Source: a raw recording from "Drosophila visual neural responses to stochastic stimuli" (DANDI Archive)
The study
The authors alter ion channel expression in single cell types of the fruit fly motion-detection circuit and ask how the timing of excitatory and inhibitory inputs relates to the speed tuning of motion detection. Mi1 is an excitatory medulla input to T4, a direction-selective cell for moving light edges.

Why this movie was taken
It is one recording of many, collected to measure the visual responses of single cell types with and without manipulation; nobody chose it for what it shows, and it may be uneventful. It shows Mi1 neurons in the optic lobe of a living female fly with a dominant-negative eag potassium channel in Mi1. One panel: two-photon fluorescence (930 nm) of GCaMP6f, brighter when calcium rises. Visual stimuli were used, but what was shown during this clip is not stored. The clip runs 0 to 59.69 s, 195 frames about 0.31 s apart, each averaging 4 raw frames (3161-3940 of 10105) and smoothed, so fast changes are blurred; times assume 13 Hz (the series header says 3 Hz). Stored frames appear motion-corrected; 46 strongly shifted raw frames were moved back, so black margins and jumps can occur. Horizontal stripes or uniform flicker are probably stray stimulus light. Contrast is fixed; scale and orientation are not recorded.

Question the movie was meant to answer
Does the calcium signal of these Mi1 neurons change during the clip and, if so, where, when and how fast?

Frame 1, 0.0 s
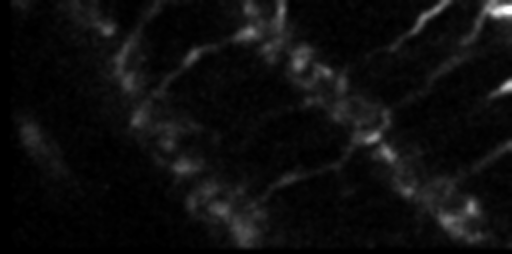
Mi1 is a columnar neuron of the fly's medulla, with about one cell for each point in visual space. Its body lies in the medulla cortex, and its neurite runs inward through the layers, arborizing mainly in M1, M5 and M9-M10. From other work, a light increment relieves inhibition from L1, so Mi1 depolarizes, calcium enters, and its cholinergic terminals in M10 excite T4 dendrites. Potassium channels such as Eag help repolarize the membrane. A dominant-negative subunit should weaken that current, perhaps prolonging or slowing Mi1 signals and so altering the timing of excitation reaching T4. This clip can report only Mi1's own calcium, not T4's tuning.

Here Mi1 neurites cross the neuropil and link two roughly parallel bands of clumped, varicose arbors, as expected for repeated columns sharing the same layers. The bands are probably two of the three arbor layers, but which two is uncertain. Strongly fluorescent processes at one edge may be neurites near the cortex or parts of a further arbor layer. GCaMP6f is modestly bright and uneven, with a few brighter varicosities in the band nearer those processes. This could reflect calcium, indicator expression or focal depth, so one frame cannot separate active columns from resting ones; it serves as the starting reference.

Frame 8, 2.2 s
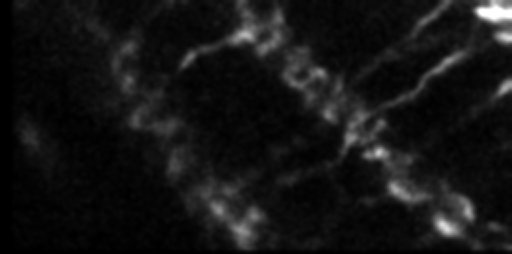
Mi1 arbors brighten together at the start, and then the fly's brain shifts in depth. Between 0 and 0.6 s the varicosities of both bands brighten by about 45% while their layout is mostly kept, which fits a shared calcium rise, although an extra linking neurite also appears. They settle back part-way by about 1.5 s.

Between about 1.2 and 1.8 s the focal plane cuts different parts of the array. One neurite running into the band nearer the bright processes becomes sharp and bright along its length, while neighbours on both sides fade. Of the neurites linking the two bands, one loses the stretch nearest the far band and another dims. Arbors also change outline, with a ring of varicosities appearing at one end of the nearer band. This exchange of branches is what tissue movement through the plane produces, probably from muscle activity in the living fly; in-plane correction cannot undo it.

The rebrightening by 2.2 s could therefore mix calcium with focus, and the effect of reduced Eag current cannot be judged.

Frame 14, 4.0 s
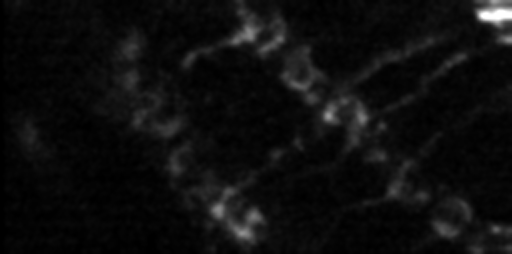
Mi1 arbors across both bands dim together between 3.4 and 4.0 s, most likely because calcium falls in many columns at once. Mean arbor brightness drops by about 40%, while most varicosities keep their positions and outlines. The end ring and the arbor beside it lose about 60%, the far band's arbor at the opposite end about a third, and the far band's brightest arbor only about a tenth. A fall of this kind, largely complete in about 0.6 s, would follow if a shared visual drive ended and calcium was cleared.

Slow depth drift runs through the same interval but is a smaller change. The sharp neurite entering the nearer band fades while its neighbour becomes clearer. Farther along that band, a bright clump thins to a branch point that joins an incoming neurite to one running on toward the far band, the course expected of a single Mi1 axon passing through one arbor layer to the next. A neurite reaching the far band's brightest arbor also becomes clear. This drift probably adds to the dimming of some branches, so the exact size of the calcium fall is uncertain.

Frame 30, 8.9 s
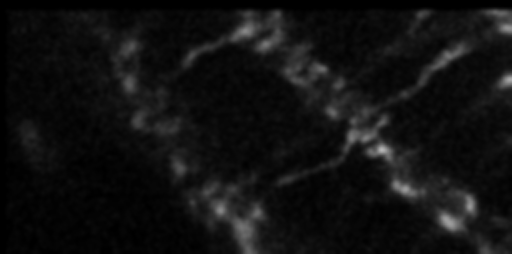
Mi1 stays in a low state for about 4 s and then brightens together from about 8.6 s, probably as calcium enters many columns at once. Arbors hold their shapes and dim level until about 6.2 s, then both bands smear at 6.5 s as tissue moves within the averaged frames, and by 7.4 s the open arbors in the middle of the nearer band have been replaced by other varicosities.

During the dim state the end ring brightens alone twice, near 6.2 and 7.4 s, roughly doubling each time. The first coincides with the onset of movement; the second is gone by 8.0 s with the rest of the array little changed, so it may be a brief calcium signal in one column.

From 8.3 to 8.9 s the nearer-band varicosities roughly double and far-band arbors brighten by 40-60% at nearly the same positions. One incoming neurite sharpens on its way into the band, so refocusing contributes, but a rise shared by both bands and their neurites fits a common calcium increase better. Within this interval alone it cannot be tied to a stimulus or to reduced Eag current.

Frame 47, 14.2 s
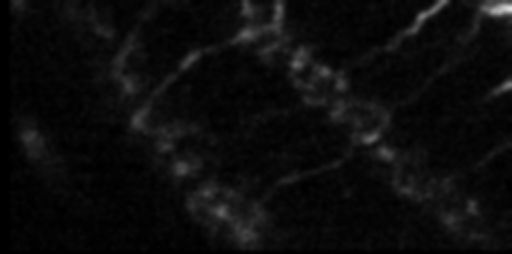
Mi1 calcium probably stays raised in many columns for about 5 s and then falls together. After a brief dip at 9.5 s, arbors of both bands remain bright through 13.2 s even as the brain moves. At 10.8 s extra neurites appear on the incoming side and between the bands, and by 11.7-12.3 s the 8.9 s pattern largely returns, so these exchanges are movement laid over a sustained signal.

A larger shift between 12.3 and 13.2 s, when the correction margin also moves, fills in one Mi1 axon from its nearer-band arbor to a far-band arbor, showing a single column joining two layers. The array then dims without changing plane: from 13.2 to 14.2 s that axon, the rings and the varicosities keep their layout while most arbors fall to 40-60% of their brightness, and the end ring and the arbor beside it lose more. Calcium being cleared fits this better than refocusing.

This fall comes about 10 s after the one near 3.7 s, which hints at a repeating input. It takes about 1 s, but without a control it says nothing firm about reduced Eag current.

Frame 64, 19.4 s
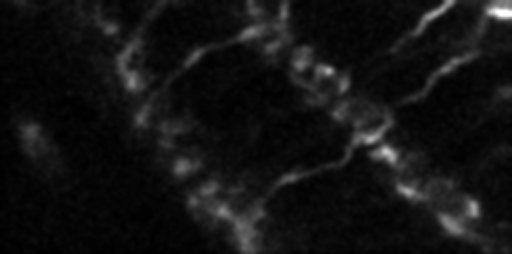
Mi1 rests in its dim state for about 4 s and then brightens as a whole, the second such rise and about 10 s after the first. From 14.2 to 18.5 s both bands stay low while the brain drifts, one axon linking the bands losing its far stretch by 16.0-16.6 s.

Within this quiet period the end ring alone brightens about fourfold between 16.3 and 16.9 s and has dropped by more than half by 17.8 s, keeping its outline while the other arbors hardly change. That fits a brief calcium pulse in one column, though slight tilt at that end is possible because a nearby edge process is also visible.

At 18.8 s the ring brightens again about threefold in a single frame, and by 19.4 s nearer-band varicosities, incoming neurites, linking axons and far-band arbors have followed. Linking axons regain their 14.2 s course, yet in that similar plane most arbors are now two to three times as bright as at 14.2 s. This favours shared calcium entry, probably visually driven, over better focus or additive stray light.

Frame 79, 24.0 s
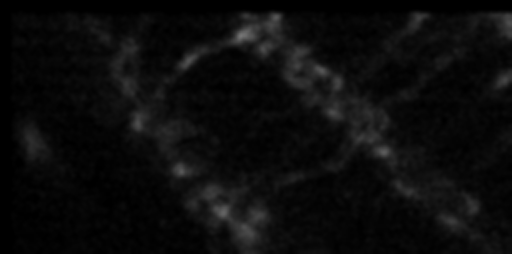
Mi1 calcium probably stays high across the array for about 4 s more and then falls in many columns at once, the third such fall at roughly 10 s intervals. The brain moves meanwhile: at 20.3-20.9 s incoming neurites and a ring-like arbor appear at one end of the nearer band, and part of another axon emerges between the bands. By 22.5 s the array is largely back in its 19.4 s layout. Brightness stays high throughout these changes of plane, so it does not simply follow focus.

At 23.4 s an incoming neurite is sharp, meeting its arbor and an onward axon in one column. By 24.0 s, arbors at the opposite end of the far band lose almost half, mid-nearer-band arbors a similar share, and the end ring and the arbor beside it about two thirds, while the linking axon farther from the ring loses least.

The correction margin jumps at 23.7-24.0 s and some branches soften, so movement adds to the unevenness. The synchrony and timing nevertheless favour calcium clearance within about 0.6-0.9 s.

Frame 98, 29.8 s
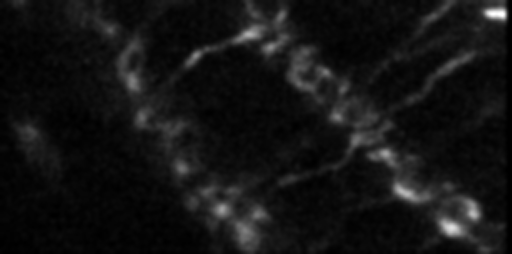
Mi1 stays in its dim state until about 28.3 s and then brightens together for the third time, again about 10 s after the previous rise. From 24.0 to 28.0 s arbors and linking axons largely keep their layout at low brightness, fading a little further by 28.0 s.

Against this quiet background the end ring pulses by itself near 24.6, 25.8 and 27.1 s. Each time it brightens about two- to two-and-a-half-fold within one frame and has faded within 0.6-0.9 s, while mid-band and far-band arbors change much less. Brief calcium entry into one Mi1 column fits this repeated, local pattern, although slight tilt at that end remains possible.

Between 28.3 and 29.8 s the ring and its adjacent crescent-shaped arbor brighten first, and the middle of the nearer band, far band and linking axons follow, reaching about twice their dim level. Some incoming neurites also sharpen, so focus contributes. Additive stray light would not scale the processes themselves, so shared and probably visually driven calcium entry is the best reading. Whether reduced Eag current alters these signals needs a control.

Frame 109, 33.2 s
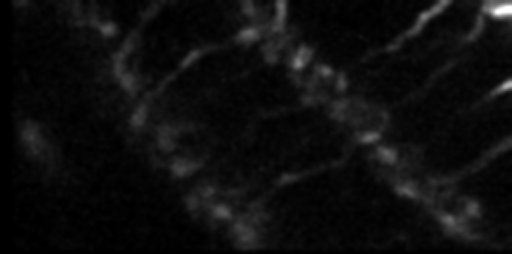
Mi1's broad calcium signal persists through most of this interval while the brain moves, and only begins to fall at its end. Both bands are brightest near 30.8 s, dim by about 30% at 31.4 s and recover to nearly the same level by 32.6 s. A new bright process emerges on the incoming side as they dim, so movement contributes, but the recovery shows that the raised state had not ended.

By 32.0 s the plane has clearly changed: incoming neurites appear, one leading to the end ring, and both linking axons extend farther toward far-band arbors. Arbors stay bright in this different plane, which argues against focus alone setting the brightness.

Between 32.6 and 33.2 s the same layout then dims by about a third across both bands, while the neurite to the end ring traces farther inward. This comes about 10 s after the fall near 23.7 s and probably marks the start of shared calcium clearance. Slight refocusing is mixed in, so the recovery time cannot yet be used to judge reduced Eag current.

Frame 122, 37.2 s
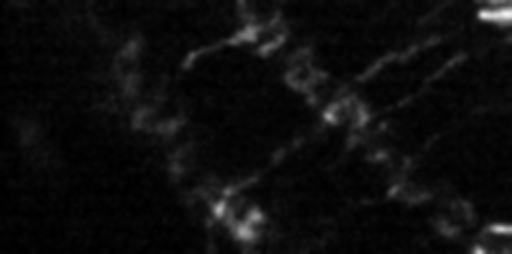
Mi1 completes its shared fall by 34.5 s, and one column then gives a brief pulse while the rest stay dim. Between 33.8 and 34.5 s arbors of both bands lose about 40% together, and at 34.8 s a layout much like that of 32.6 s is seen at about half the brightness. Calcium clearance fits, with some softening from movement.

Movement in depth follows in the dim state. Between 35.1 and 36.0 s arbors in the middle of the nearer band sharpen into rings and two incoming neurites become clear. The old linking axon on that side gives way to another, which by 37.2 s runs from the middle ring to the brightest far-band arbor, probably one column joining two layers.

The nearer band's end ring, faint at 35.7 s, brightens about fourfold by 36.0 s and holds at 36.3 s, then loses more than half by 36.9 s with its outline kept, while other arbors change far less. Calcium entering and leaving one column is the likelier cause. A bright process emerges beside the ring as it fades, so tilt is not excluded, and Eag's effect needs a control.

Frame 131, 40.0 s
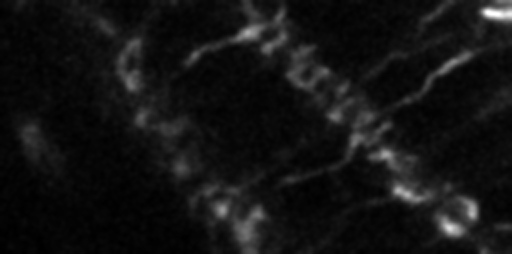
One Mi1 column pulses alone, and then the whole array brightens for the fourth time. The nearer band's end ring brightens two- to threefold between 37.2 and 37.5 s, peaks at 37.8 s and is back to its dim level by 38.5 s, keeping its outline while the middle ring, far-band arbor, incoming neurites and linking axon stay nearly level. This is a clean rise and decay over about 1 s, best explained by calcium entering and leaving one column. The fall of about 0.7 s argues against a strongly prolonged signal here, though without a control it cannot show what reduced Eag current does.

At 38.8 s the ring brightens threefold again, now with the arbor beside it, and by 40.0 s varicosities of both bands have roughly doubled. This rise begins about 10 s after the one at 28.3 s, so a regularly recurring, probably visual, drive to many columns is likely.

Between 39.1 and 40.0 s the linking axon fades as a neighbouring one appears, the middle ring breaks into other varicosities and a far-band ring sharpens, so refocusing shapes which branches are seen but is unlikely to cause the shared rise.

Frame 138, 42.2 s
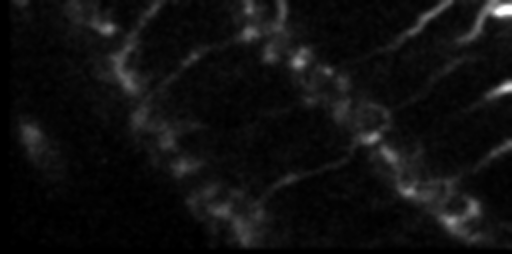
Mi1 remains in its raised state while the brain drifts in depth and brings new parts of the columns into the plane. The end ring dims by about a third between 40.0 and 40.3 s and its outline breaks up as bright processes emerge on the incoming side, so this is no clean decay.

From 40.6 s another incoming neurite appears and, by 41.8 s, can be followed to a faint arbor beside the end ring, while the incoming neurite nearer mid-band fades. Meanwhile the far-band ring is replaced by an arbor joined to a linking axon, and the neighbouring linking axon extends to the far band as it thins. This stepwise exchange along whole neurites fits refocusing.

Both bands dim by about a third by 41.2 s and partly recover by 42.2 s, never returning to the low level of 38.5 s. Brightness that persists through such a large change of plane fits sustained calcium across the array; the smaller swings could be either calcium or focus.

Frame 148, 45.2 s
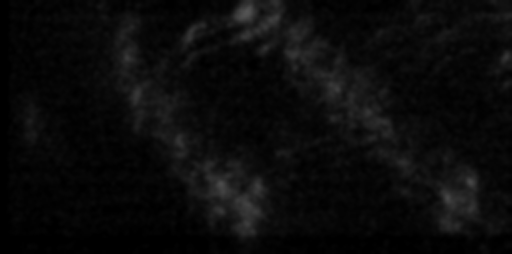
Mi1's shared calcium signal probably falls again, just before a fast brain movement smears the view. Until 43.4 s arbors stay bright, and the linking axon farther from the end ring brightens and fills in to the far band, tracing one column between two layers.

Between 43.4 and 44.3 s mean arbor brightness roughly halves. Mid-nearer-band arbors, the arbor beside the end ring and the far-band arbors opposite it lose about half or more, and incoming neurites and bright edge processes fade too. That linking axon and the far-band arbors nearest the end ring hardly dim. The plane shifts during this fall, so tilt probably explains part of the unevenness. Falls have now come at about 4.0, 13.8, 24.0, 33.8 and 44.0 s, a regularity that a recurring drive explains better than chance movement.

The end ring's region briefly doubles at 44.9 s, and by 45.2 s both bands smear and the linking axon appears as parallel copies because tissue moved between the averaged raw frames. That late brightening is therefore not evidence of calcium entry, and no clean decay time bearing on Eag can be measured.

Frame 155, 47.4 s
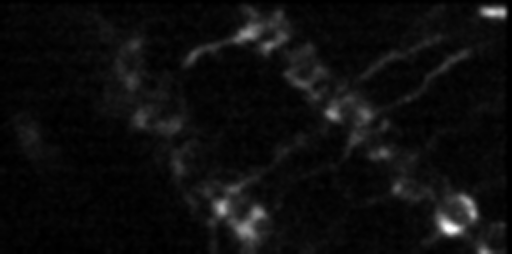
One Mi1 column pulses strongly while the rest of the array stays in its dim state. The parallel copies of the linking axon merge by 45.5 s, confirming motion blur, and by 45.8 s incoming neurites and ring-like arbors are sharp, the end ring among them. After brief softening at 46.2 s, the ring is dim at 46.5-46.8 s although the rest of the nearer band is sharp. Movement between those frames leaves the cause of that dimming unclear.

From 46.8 to 47.4 s, the end ring then brightens more than threefold, largely keeping its outline, while the incoming neurites and most other arbors hold their shape and brightness. Calcium entering that column's arbor, perhaps through visually driven depolarization, fits this local rise over about 0.6 s and resembles the pulse of 37.2-38.5 s. One linking axon becomes clearer by 47.4 s, so slight refocusing or tilt at that end remains possible. The ring has not yet decayed, so Eag's influence on recovery cannot be judged.

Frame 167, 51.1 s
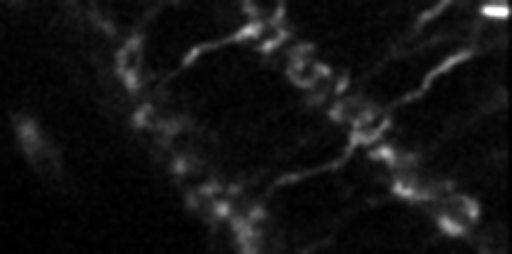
One Mi1 column finishes a calcium pulse, and then the whole array brightens for the fifth time. The end ring falls to about a third of its peak between 47.4 and 48.0 s and stays low through 48.3 s, keeping its outline while other arbors change little. If it is calcium, the fall within about 0.6 s argues against a strongly prolonged signal here, but without a control it says nothing firm about reduced Eag current.

Between 48.6 and 48.9 s the ring brightens nearly threefold, with the arbor beside it, and by 49.2 s incoming neurites and other nearer-band arbors follow. By 51.1 s mean arbor brightness across both bands is more than double its 48.6 s level. Much of the first part of this rise happens with the layout nearly unchanged, and it starts about 10 s after the rise at 38.5 s. A recurring, probably visual, drive reaching many columns, and the end column slightly first, fits best.

The brain also moves: at 49.8 s processes double within the averaged frames, and by 51.1 s one linking axon has faded while its neighbour fills in from mid-band to the far band. The ring's modest dimming after 49.8 s therefore probably includes refocusing.

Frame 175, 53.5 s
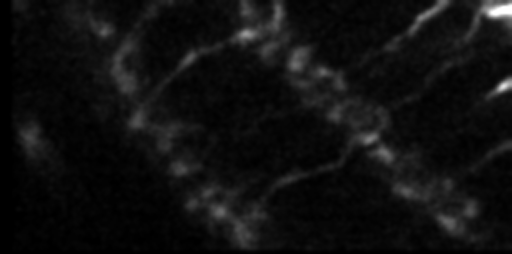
Mi1 keeps its raised, array-wide signal while the brain rocks in depth, and begins to dim at the end. Between 51.1 and 52.0 s a bright process and a second, fainter incoming neurite emerge near the end of the nearer band, while the incoming neurite serving mid-band loses part of its brightness. The second one retreats at 52.6 s, then the exchange runs the other way again by 53.5 s. The linking axon farther from the end ring meanwhile fills in to a far-band arbor, joining two layers of probably one column.

Arbors of both bands dip together by about a quarter at 51.7 s, recover at 52.0 s and dip again at 52.3 s, but never approach their dim-state level. Such brief shared swings could be calcium or focus. The persistent brightness through changing planes is better explained by sustained calcium.

Between 53.2 and 53.5 s the end ring and the arbor beside it dim by about 40%, and most other arbors by less. This could be the start of another shared calcium fall, with refocusing mixed in.

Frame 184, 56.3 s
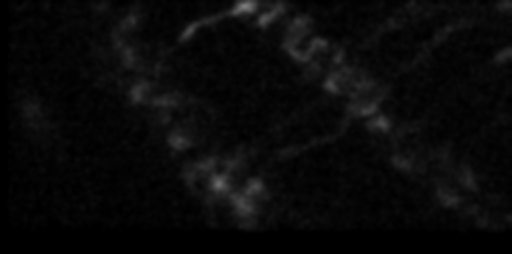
Mi1's array-wide calcium signal falls for the sixth time, and one column then gives a small pulse. Between 53.2 and 54.2 s mean arbor brightness drops by about half in both bands, incoming neurites and linking axons, while the layout is largely kept. Shared calcium clearance over about 1 s fits this better than a change of plane, and it comes 10 s after the fall near 44.0 s.

Between 54.5 and 54.8 s two varicosities of the end ring brighten about twofold or more while other arbors stay dim. The ring holds at 55.1 s and is dimmer at 55.4 s. That local rise within about 0.3 s fits calcium entering one column better than refocusing of the whole array. A slight tilt could still bring brighter branches into focus, because the ring's outline also sharpens.

By 56.0 s both bands smear and one linking axon doubles as tissue moves between averaged frames. At 56.3 s mid-band arbors are sharp in new, curved shapes and the ring is faint, so the pulse's recovery cannot inform Eag's role.

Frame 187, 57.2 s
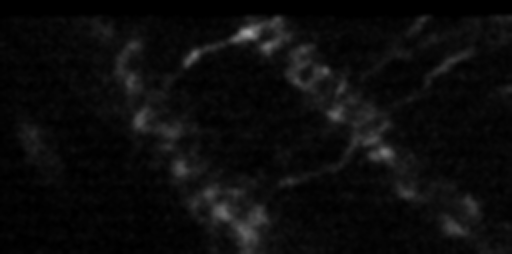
The Mi1 column at the end of the nearer band shows another fast candidate calcium pulse while the array stays dim. Between 56.3 and 56.6 s its ring brightens two- to threefold, chiefly in two varicosities on opposite sides, while mid-band arbors and incoming neurites change much less and far-band arbors only slightly. Calcium entry into one arbor, probably through depolarization, fits this rise within about 0.3 s.

The ring dims by 56.9 s as the linking axon blurs with movement, and dims a little more by 57.2 s, even though that axon, incoming neurites and mid-band rings have sharpened. General refocusing should not dim one arbor alone, so calcium clearance is likely, although the correction margin jumps and local tilt remains possible.

This pulse peaks about 1.5 s after the one at 55.1 s, like the spacing between the ring's peaks at 45.8 and 47.4 s, while earlier pulses were about 1.2 s apart. That hints at a recurring input within the dim periods, but not a strict rhythm, and the stimulus is unknown. The short decay again suggests no strongly prolonged signal here; Eag's effect needs a control.

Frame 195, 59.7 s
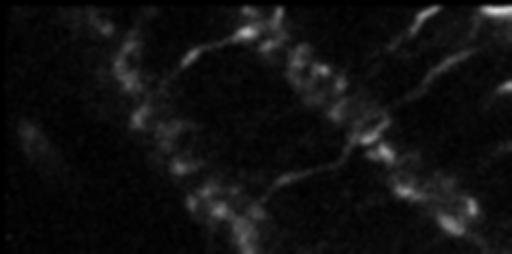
The Mi1 column at the end of the nearer band gives one more brief pulse, and then the whole array starts its sixth shared rise. The ring roughly doubles between 57.5 and 57.8 s while mid-band and far-band arbors stay level or dim, so general refocusing is a poor explanation. It fades by about a third by 58.5 s, so it does not stay bright in a way that reduced Eag current might be thought to cause. This pulse comes about 1.2 s after the one at 56.6 s.

The ring brightens again at 58.8 s, when the upper linking axon is doubled by movement within the averaged frames. From 58.8 to 59.7 s arbors of both bands brighten together by about half, and the mid-nearer-band arbor about twofold. By 59.4 s the plane has shifted, with bright edge processes emerging and one linking axon extending to the far band, so focus contributes. At 59.7 s the layout partly resembles 57.2 s, yet most arbors are brighter.

The rise starts about 10 s after the one at 48.6 s. The clip therefore ends with a slow, shared calcium rhythm probable across the array, and faster local pulses probable in one column.

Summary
Mi1 cells are columnar medulla neurons. In other work, light increments depolarize them and light decrements or L1 activity lower their calcium [PMC6079023], and their terminals excite T4. Eag-type potassium current should help repolarize them, so a dominant-negative subunit might prolong or slow their signals.

Here Mi1 neurites enter a band of varicose arbors, and linking axons join it to a farther band, probably single columns spanning two layers. Both bands alternate between a bright and a dim state with a 10 s period. They rise near 8.6, 18.8, 28.5, 38.8, 48.9 and 58.8 s and fall near 3.7, 13.8, 23.7, 33.5, 43.7 and 53.8 s, so each bright state lasts about 5 s. The best explanation is calcium rising and falling together in many columns, probably under a recurring visual drive.

Brain movement in depth is real and is laid over this rhythm, swapping neurites along whole lengths at 1.2-1.8, 6.5-7.4, 12.3-13.2 and 43.7-45.2 s. In the dim states the end ring of the nearer band also pulses alone, for example near 16.9, 24.6, 25.8, 27.1, 36.3, 37.8, 47.4, 56.6 and 57.8 s, probably through calcium entering one column.

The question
Yes, calcium very probably changes, both across the array and in one column. In similar focal planes the arbors are about 1.9 times as bright in the bright as in the dim state, whereas bright states of different cycles match closely. Nearer-band arbors change about twofold, many far-band arbors about 1.5-fold, and the far-band arbors nearest the end ring least. Rises take about 0.5-1.5 s and falls about 0.6-1 s. The brightness scales with the processes while the empty background changes far less, which argues against stray light. Another recording of this fly shows a 10 s rhythm too. Movement locked to the same rhythm could add to the swing.

In the end ring, local pulses rise about two- to fourfold in 0.3-0.6 s and fall in about 0.6-0.9 s, best seen at 37.2-38.5 and 46.8-48.0 s; local tilt is not excluded. Averaging hides faster kinetics. Without the stimulus record or matched controls, the movie cannot show what drove the changes or whether reduced Eag current altered them.

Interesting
First, at several rises (18.8, 28.6, 38.8, 48.9 s) the end ring brightens about 0.3-0.6 s before most of the array. Its column may see the stimulus first, or may be more sensitive. My confidence is moderate. Aligning raw frames to the stimulus record would test this.

Second, in the dim states the end ring's pulses come about 1.2-1.5 s apart, without a strict rhythm. One column may be receiving faster local input, or the tissue may tilt at that end. My confidence is low to moderate. A calcium-insensitive second fluorophore would separate these.

Third, several nearer-band arbors form rings around dim centres, as at mid-band at 37.2 s. In the larval medulla, Mi1 growth cones surround R8, which surrounds R7 [PMC12346307], so adult branches may also enclose other neurons' processes, but what fills the centre here is a guess. Separately, a faint patch beyond the far band brightens about 1.7-fold with the array, so it probably contains the indicator; whether it is a cell body, another layer or another cell is unknown. A depth stack with layer and photoreceptor markers would show both.

